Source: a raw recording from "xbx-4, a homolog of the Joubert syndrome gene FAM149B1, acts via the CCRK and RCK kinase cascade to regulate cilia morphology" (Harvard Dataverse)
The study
The authors filmed GFP-tagged XBX-4, homolog of the Joubert syndrome protein FAM149B1, in sensory cilia of live wild-type worms and dyf-18 mutants (DYF-18 is the worm CCRK kinase), making kymographs and measuring particle velocities. Three reporters cover AWA, amphid and phasmid cilia. All recordings were deposited, including those filed as not moving or discarded, so movement should not be assumed.

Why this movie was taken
It is one of several AWA recordings in the dyf-18 mutant, for comparison with wild type. It shows the head of a live worm; AWA is an olfactory neuron. Grey is XBX-4::GFP from a gpa-4-derived AWA promoter (promoter and tag order inferred from the file name); dendrites and autofluorescence may also appear. Single panel, single plane, 512 x 512 px, 0.133 µm per pixel (about 68 µm across); 243 frames, 0.301 s apart, 0 to 72.8 s. No stimulus is recorded; age, immobilisation and body orientation are unknown. Lightly smoothed, fixed contrast, gamma 0.5 (bright spots may clip), no bleach correction. Probably motion-aligned: shifting black edges and whole-image jumps or rotations can be artefacts.

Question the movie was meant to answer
Where is XBX-4::GFP in AWA cilia of a dyf-18 mutant, and does any of it move along them; if so, in which direction and how fast?

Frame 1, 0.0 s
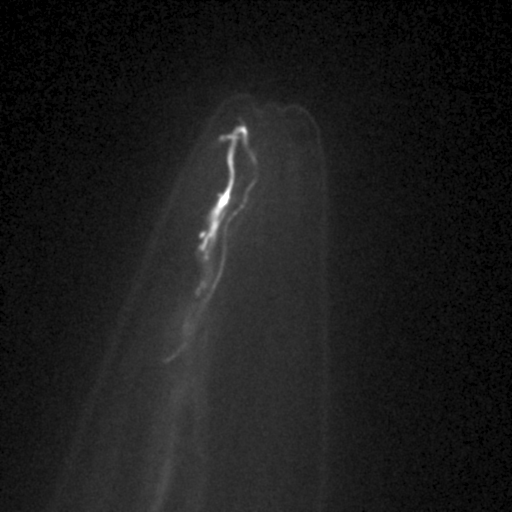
AWA is a paired olfactory neuron whose dendrite runs to the nose and ends in a cilium. In wild type this cilium normally splits into fine branches within the amphid sheath glia, and the branch membranes carry odour receptors such as ODR-10. Intraflagellar transport builds it: kinesins carry cargo from the base toward the tips, and dynein brings it back. In other work, DYF-18/CCRK acts through its relative DYF-5/MAK to restrain cilium length, partly by regulating this transport, and in AWA to shape the branching (PMC9391949). Here DYF-18 is missing, and the recording asks where XBX-4::GFP sits and whether it travels.

At this moment XBX-4::GFP is concentrated in an irregular ciliary array. It is strongest in a thickened stretch about 13–20 µm behind the lips, probably near the ciliary base. Short, knobbly offshoots lie at its rear, and a bright trunk runs forward to a hooked, side-branched end about 4 µm under the lips. From that end a much thinner process turns back and can be traced for about 35 µm toward the body. It is probably an overgrown ciliary branch, as expected if length control is lost, although a crossing process from another cell, or a dendrite, could look similar. Broad, dim strands farther back may be dendrites or autofluorescence. Distinct beads dot the thin process, but one frame cannot show whether they are moving.

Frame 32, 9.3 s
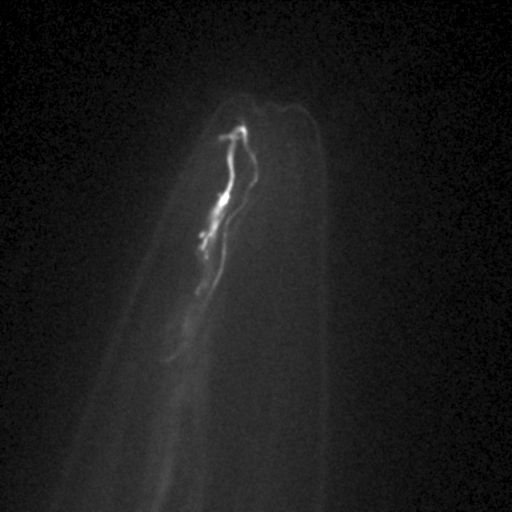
XBX-4::GFP is travelling along the cilium, on what are almost certainly intraflagellar transport trains, while the cilium itself holds its shape. In the trunk, faint particles leave the thickened stretch and run forward to the hook at about 0.5 µm/s. Past the hook, in the thin process, beads keep going the same way along the cilium, which now means toward the body. Opposite directions in the two limbs cannot come from head motion, and both are outward if the base lies at the thickened stretch. So the thin process is probably a ciliary continuation of the trunk, and loss of DYF-18 does not abolish anterograde movement.

The short bright segment in the oblique stretch at about 3 s is one such train. It starts about 10 µm past the hook, moves at roughly 0.7 µm/s, then quickens to just over 1 µm/s and is in the rear strand by 9.3 s, leaving the oblique stretch smoother behind it. A following train brightens the bend nearer the nose. The change resembles the known handover from slow kinesin-II to faster OSM-3 (PMC5331336), but no motor is labelled here.

The thickened stretch and offshoots show no resolvable movement, though bright static signal could hide it. The process's far end looks fainter but has not retracted, which fits defocus or bleaching.

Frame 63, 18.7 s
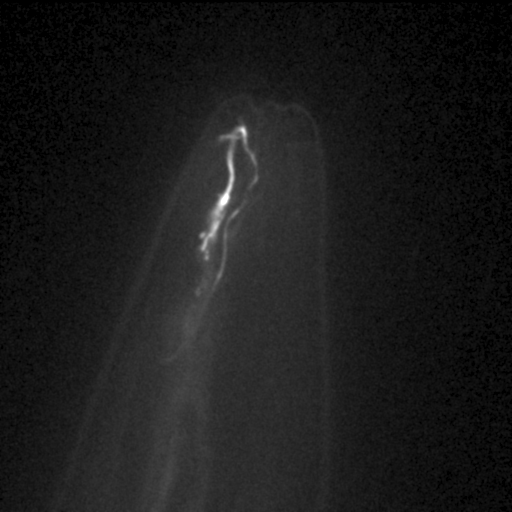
Outward transport of XBX-4::GFP continues, and one particle also returns. The large train of the first seconds runs down the rear strand at about 1.3 µm/s and fades some 23 µm past the hook at about 14 s. A second bright train leaves the bend at about 12 s and moves at 0.6–0.7 µm/s, so that by 18.7 s it forms the distinct segment, about 1.5–2 µm long, at the rear end of the oblique stretch. The dimmer gap behind it is cilium between trains, made darker by some local defocus. Trunk particles still move forward at about 0.5 µm/s.

Between about 9 and 14 s one faint particle runs the other way, from the rear strand through the bend toward the hook, at about 3 µm/s. It crosses roughly 18 µm without stopping. This is probably retrograde transport by IFT-dynein, although in phasmid-type worm cilia such trains average about 1.7 µm/s (PMC5331336), and a single track gives only a rough speed.

The thickened stretch and knobbly offshoots hold most of the signal without visible movement, suggesting a retained pool beside the moving one. The process's faint far end is still present, which again argues against retraction.

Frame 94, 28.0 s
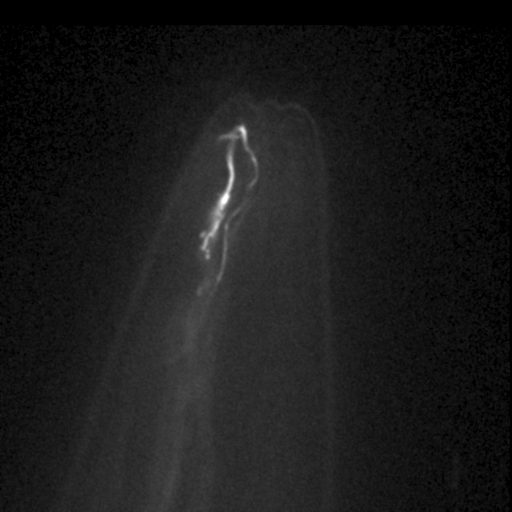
The bright XBX-4::GFP train leaves the oblique stretch and runs down the rear strand, the clearest case of transport in this cilium. It lies about 12.5 µm past the hook at 18.7 s, rounds the corner into the rear strand near 21 s, reaches about 16 µm at 22.9 s and 21 µm at 27.7 s, then fades near 23 µm. Its speed rises from about 0.6 µm/s in the oblique stretch to 1.1 µm/s in the rear strand. Behind it the oblique stretch evens out by 28.0 s because the train has moved on.

Other worm cilia show the same pair of speeds, about 0.55 µm/s with kinesin-II alone and 1.2 µm/s with OSM-3 alone (PMC3112216), so both motors probably still work without DYF-18. Tilt in depth would lower apparent speed, but would have to exceed 60° to mimic the whole difference.

Other particles leave the hook at about 0.5 µm/s and move forward along the trunk at a similar speed. Focus changes as well: the lip outline softens and the curled far end nearly disappears while the head drifts by about 3 µm, mostly corrected by alignment, so that fading is not evidence of retraction. The thickened stretch, offshoots and hooked end keep most of the XBX-4::GFP, as a pool without resolvable movement in the first two.

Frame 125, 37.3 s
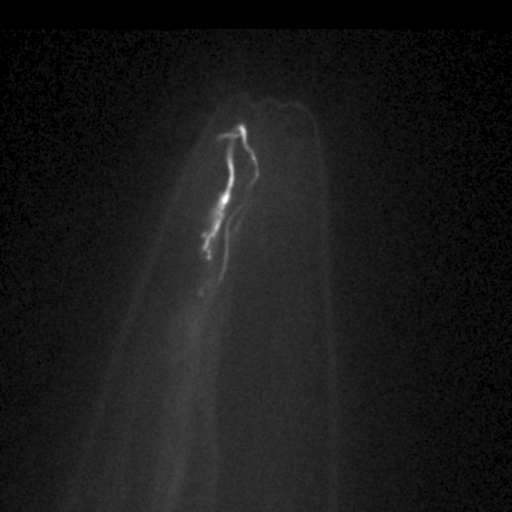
XBX-4::GFP keeps moving outward while a second fine ciliary branch becomes easier to see. Particles pass from the thickened stretch up the trunk at about 0.45–0.5 µm/s and go on from the hook to the bend at about 0.45 µm/s, brightening the descending branch in turn. Fainter ones cross the rear strand at about 1 µm/s, so the speed step along the process persists.

Beside the rear of the oblique stretch a second faint strand, about 2–3 µm long and roughly 1.3 µm from the first, now stands out clearly and is distinct at 37.3 s. Meanwhile the link to the bend fades to a dim gap. A branch growing this fast is unlikely. More probably, small head movements tilt existing, closely packed branches within the amphid sheath through focus. I see no particle travelling along this second strand, but it is very dim.

The gap interrupts the particle tracks at the bend, and their reappearance beyond it suggests that the branch is continuous but out of focus there. The thickened stretch, knobbly offshoots and hooked end keep their shape and most of the signal.

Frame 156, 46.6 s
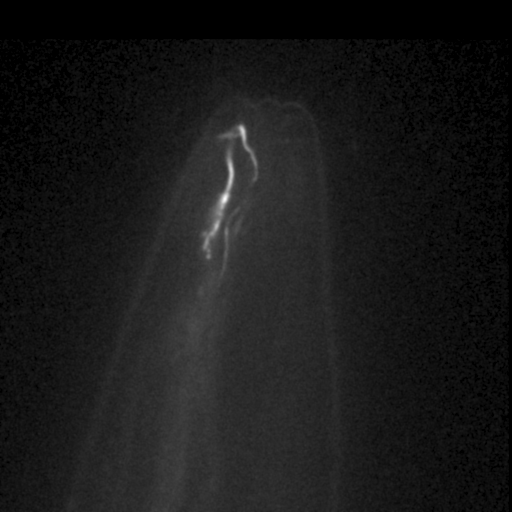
Trains of XBX-4::GFP still run through this cilium while its fine branches fade in and out of focus. The brightest one crosses the oblique branch from about 42 s and by 46.6 s sits as a bright knot at the start of the rear strand, moving at over 1 µm/s. This knot, beside an oblique branch that has just lost it, helps make the rear strand look separated. Defocus probably dims the junction too, so a break is unlikely.

Particles also stream from the hook toward the bend at about 0.55 µm/s and forward along the trunk at 0.4–0.5 µm/s. The descending branch looks smoother in single views because closely spaced particles blur together, but they continue to move. It is also brighter than at the start, while the trunk just behind the hook has lost more than half of its signal. Neighbouring parts changing in opposite directions point to tilt through focus on top of bleaching, with slow redistribution a weaker possibility.

The second strand has now stayed distinct at nearly the same spacing for about 20 s, supporting a real, pre-existing branch. The thickened stretch and knobbly offshoots keep their XBX-4::GFP in place, so a static pool and a moving one coexist in this dyf-18 cilium.

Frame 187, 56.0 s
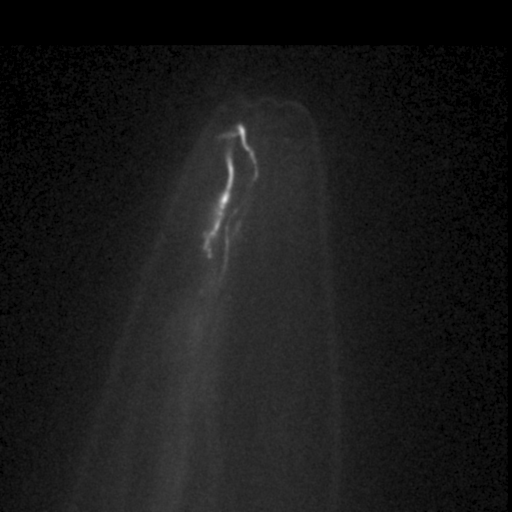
The scaffold stays put and XBX-4::GFP moves along it. The train that entered the rear strand at 46.6 s runs its length at about 1.3 µm/s and is lost near its dim end, some 22 µm past the hook, at about 52 s. Weaker trains follow it along the oblique branch and rear strand at about 1 µm/s or a little more, and particles leave the hook at about 0.5 µm/s. The faint dots on the oblique branch at 56.0 s lie on this traffic, so at least some are moving trains. The faster speed is again confined to the part beyond the bend.

The rear strand and the oblique branch, which looked separate at 46.6 s, join in one smooth curve by 48.1 s and then become patchy again. Such a quick, reversible gap, with trains passing on either side, fits a continuous branch partly out of focus. The strand beside it is still present, without resolvable movement, and a dim link toward the bend is just discernible. The branch descending from the hook looks beaded again, as expected of spaced particles in better focus.

The thickened stretch and its knobbly offshoots keep a strong, stationary signal. DYF-18 loss has therefore left a retained XBX-4::GFP pool together with sustained outward transport.

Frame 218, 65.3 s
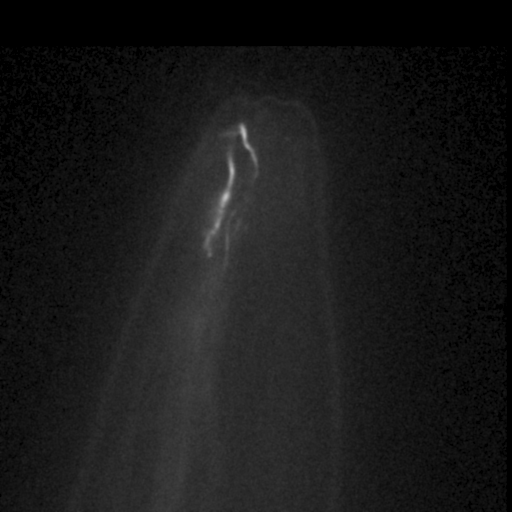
The AWA cilium shows no structural change, and its outward XBX-4::GFP transport goes on as the signal weakens. Trunk particles move forward from the thickened stretch at about 0.5 µm/s, particles leave the hook at about 0.4–0.6 µm/s, and a train descends the rear strand at about 1.15 µm/s, fading some 22–23 µm past the hook near 64–65 s. The same directions and two speeds as before mean that transport has not run down in the first minute.

The trunk and the brightest node of the thickened stretch each lose about a quarter of their signal in place, and the hook's side branch about a third. The descending branch close to the hook does not dim, so bleaching is not the whole cause. Slow tilt through focus probably adds to it, and trains bringing XBX-4::GFP there could help offset the loss. A fixed bright spot fits a retained pool, but steady entry and exit could look the same, so turnover there remains unmeasured.

The last 1.5 µm or so of the branch descending from the hook fades most clearly by 65.3 s, yet a faint trace still reaches the bend, which argues against retraction. The oblique branch sinks toward background, which hides particles crossing it, and the strand beside it persists.

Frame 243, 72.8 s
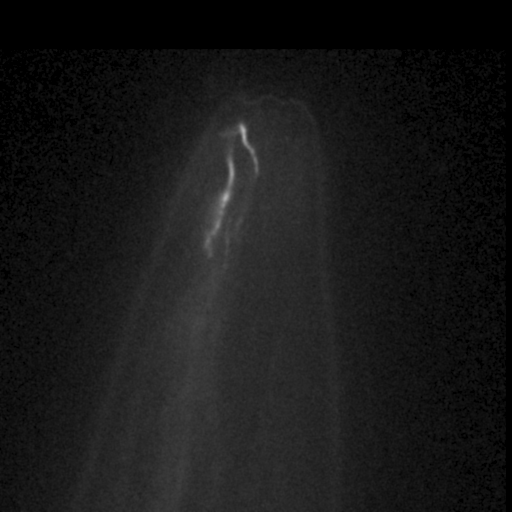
The AWA cilium ends the recording with its architecture unchanged and XBX-4::GFP still moving through it. Faint trains cross from the oblique branch into the rear strand at about 1.1 µm/s and particles leave the hook at about 0.5 µm/s, both outward, although contrast is now low. Trunk particles still head forward. The oblique branches briefly sharpen into short arcs around 66.5 s, then blur in place, and by 72.8 s a faint, diffuse link again runs from the bend toward their rear. That return supports continuous branches passing through focus, and shows that their fading at 65.3 s was not bleaching alone.

The rear strand becomes patchier, partly because spaced trains stand out on a fading background, and the knobbly offshoots soften as the lip outline also changes focus. Neither is evidence of retraction.

Over the 73 s, XBX-4::GFP moved outward at about 0.5 µm/s in the trunk and just past the hook, and at about 1.1–1.2 µm/s in the rear strand, with one clear fast return. Most of the signal nevertheless stayed in the thickened stretch, trunk and hooked end. DYF-18 is therefore dispensable for XBX-4 to occupy this cilium and travel along it. Whether its loss alters the speed, frequency or return of trains needs wild-type kymographs.

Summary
AWA extends a cilium from its dendrite tip, normally branched inside the amphid sheath, to detect odours. Intraflagellar transport builds and maintains cilia, and in other work DYF-18/CCRK helps restrain their length and regulate this transport (PMC9391949). In this dyf-18 mutant, XBX-4::GFP fills a thickened stretch probably near the ciliary base, a trunk running forward from it, knobbly offshoots and a hooked anterior end. A thin process continues from the hook back toward the body for about 35 µm (0.0 s).

XBX-4::GFP moves along this cilium throughout the 73 s. Particles run forward in the trunk, then rearward past the hook, so they travel outward along the whole path. Two bright trains, one on the oblique stretch at 3 s and one leaving the bend at 12 s, could be followed until they faded about 23 µm past the hook at 14 and 29 s. The architecture persisted. At least two fine strands are distinguishable from about 23–25 s, and they fade and return (46.6–48.1 s, 65.3–66.5 s) as expected of existing branches tilting through focus. The thickened stretch and trunk dim in place, probably through bleaching and defocus. I saw neither clear growth nor retraction.

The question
Localisation: XBX-4::GFP lies along the presumed AWA cilium, strongest in the thickened stretch, trunk and hook, and weaker in fine branches. It occupies the cilium without DYF-18, but normal abundance cannot be judged here.

Movement: yes. Outward (anterograde) speed is about 0.5 µm/s in the trunk and in the first 8 µm past the hook, about 0.7 µm/s in the oblique stretch and about 1.1–1.2 µm/s in the rear strand. One clear particle returned at about 3 µm/s over 18 µm (9–14 s). Retrograde traffic is otherwise too faint to measure. The thickened stretch and offshoots show no resolvable movement, though dense signal could hide it. Speeds are projected, so they are minima where the cilium tilts. Two other dyf-18 recordings also show moving XBX-4::GFP. In two wild-type recordings I could not resolve tracks in the fine branches, so I cannot say whether these speeds are normal.

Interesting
Trains speed up along the thin process, from about 0.5 to 1.2 µm/s. In other worm cilia these are the speeds of kinesin-II alone and OSM-3 alone (PMC3112216), so a handover between them beyond the bend is likely. I am confident of the acceleration and moderately confident of the cause. Tagged KAP-1 and OSM-3, with kap-1; dyf-18 and osm-3; dyf-18 double mutants, would test it.

The same trains' direction on both limbs suggests that trunk, hook and thin process form one looped cilium, overgrown without length control. I am fairly confident of continuity as far as the rear strand, less so for the last 10 µm, where no particle could be followed. A ciliary membrane marker, a transition-zone marker and z-stacks in both genotypes, with dyf-18 rescue in AWA, would test this.

The knobbly offshoots at the rear of the thickened stretch persist to 72.8 s. They could be branches from the periciliary membrane, which AWA forms when transport is lost (PMC11593760), or accumulated cargo. My confidence in either is low, and transport clearly continues here. Base and membrane markers, or electron microscopy, could separate them.

The branch descending from the hook brightens, while the trunk's anterior end fades from the first seconds. Tilt through focus is likeliest. Since trains run through this branch, slow gain of XBX-4 is also possible. A co-expressed membrane reference would correct for focus, and bleaching the branch and watching recovery would measure exchange.

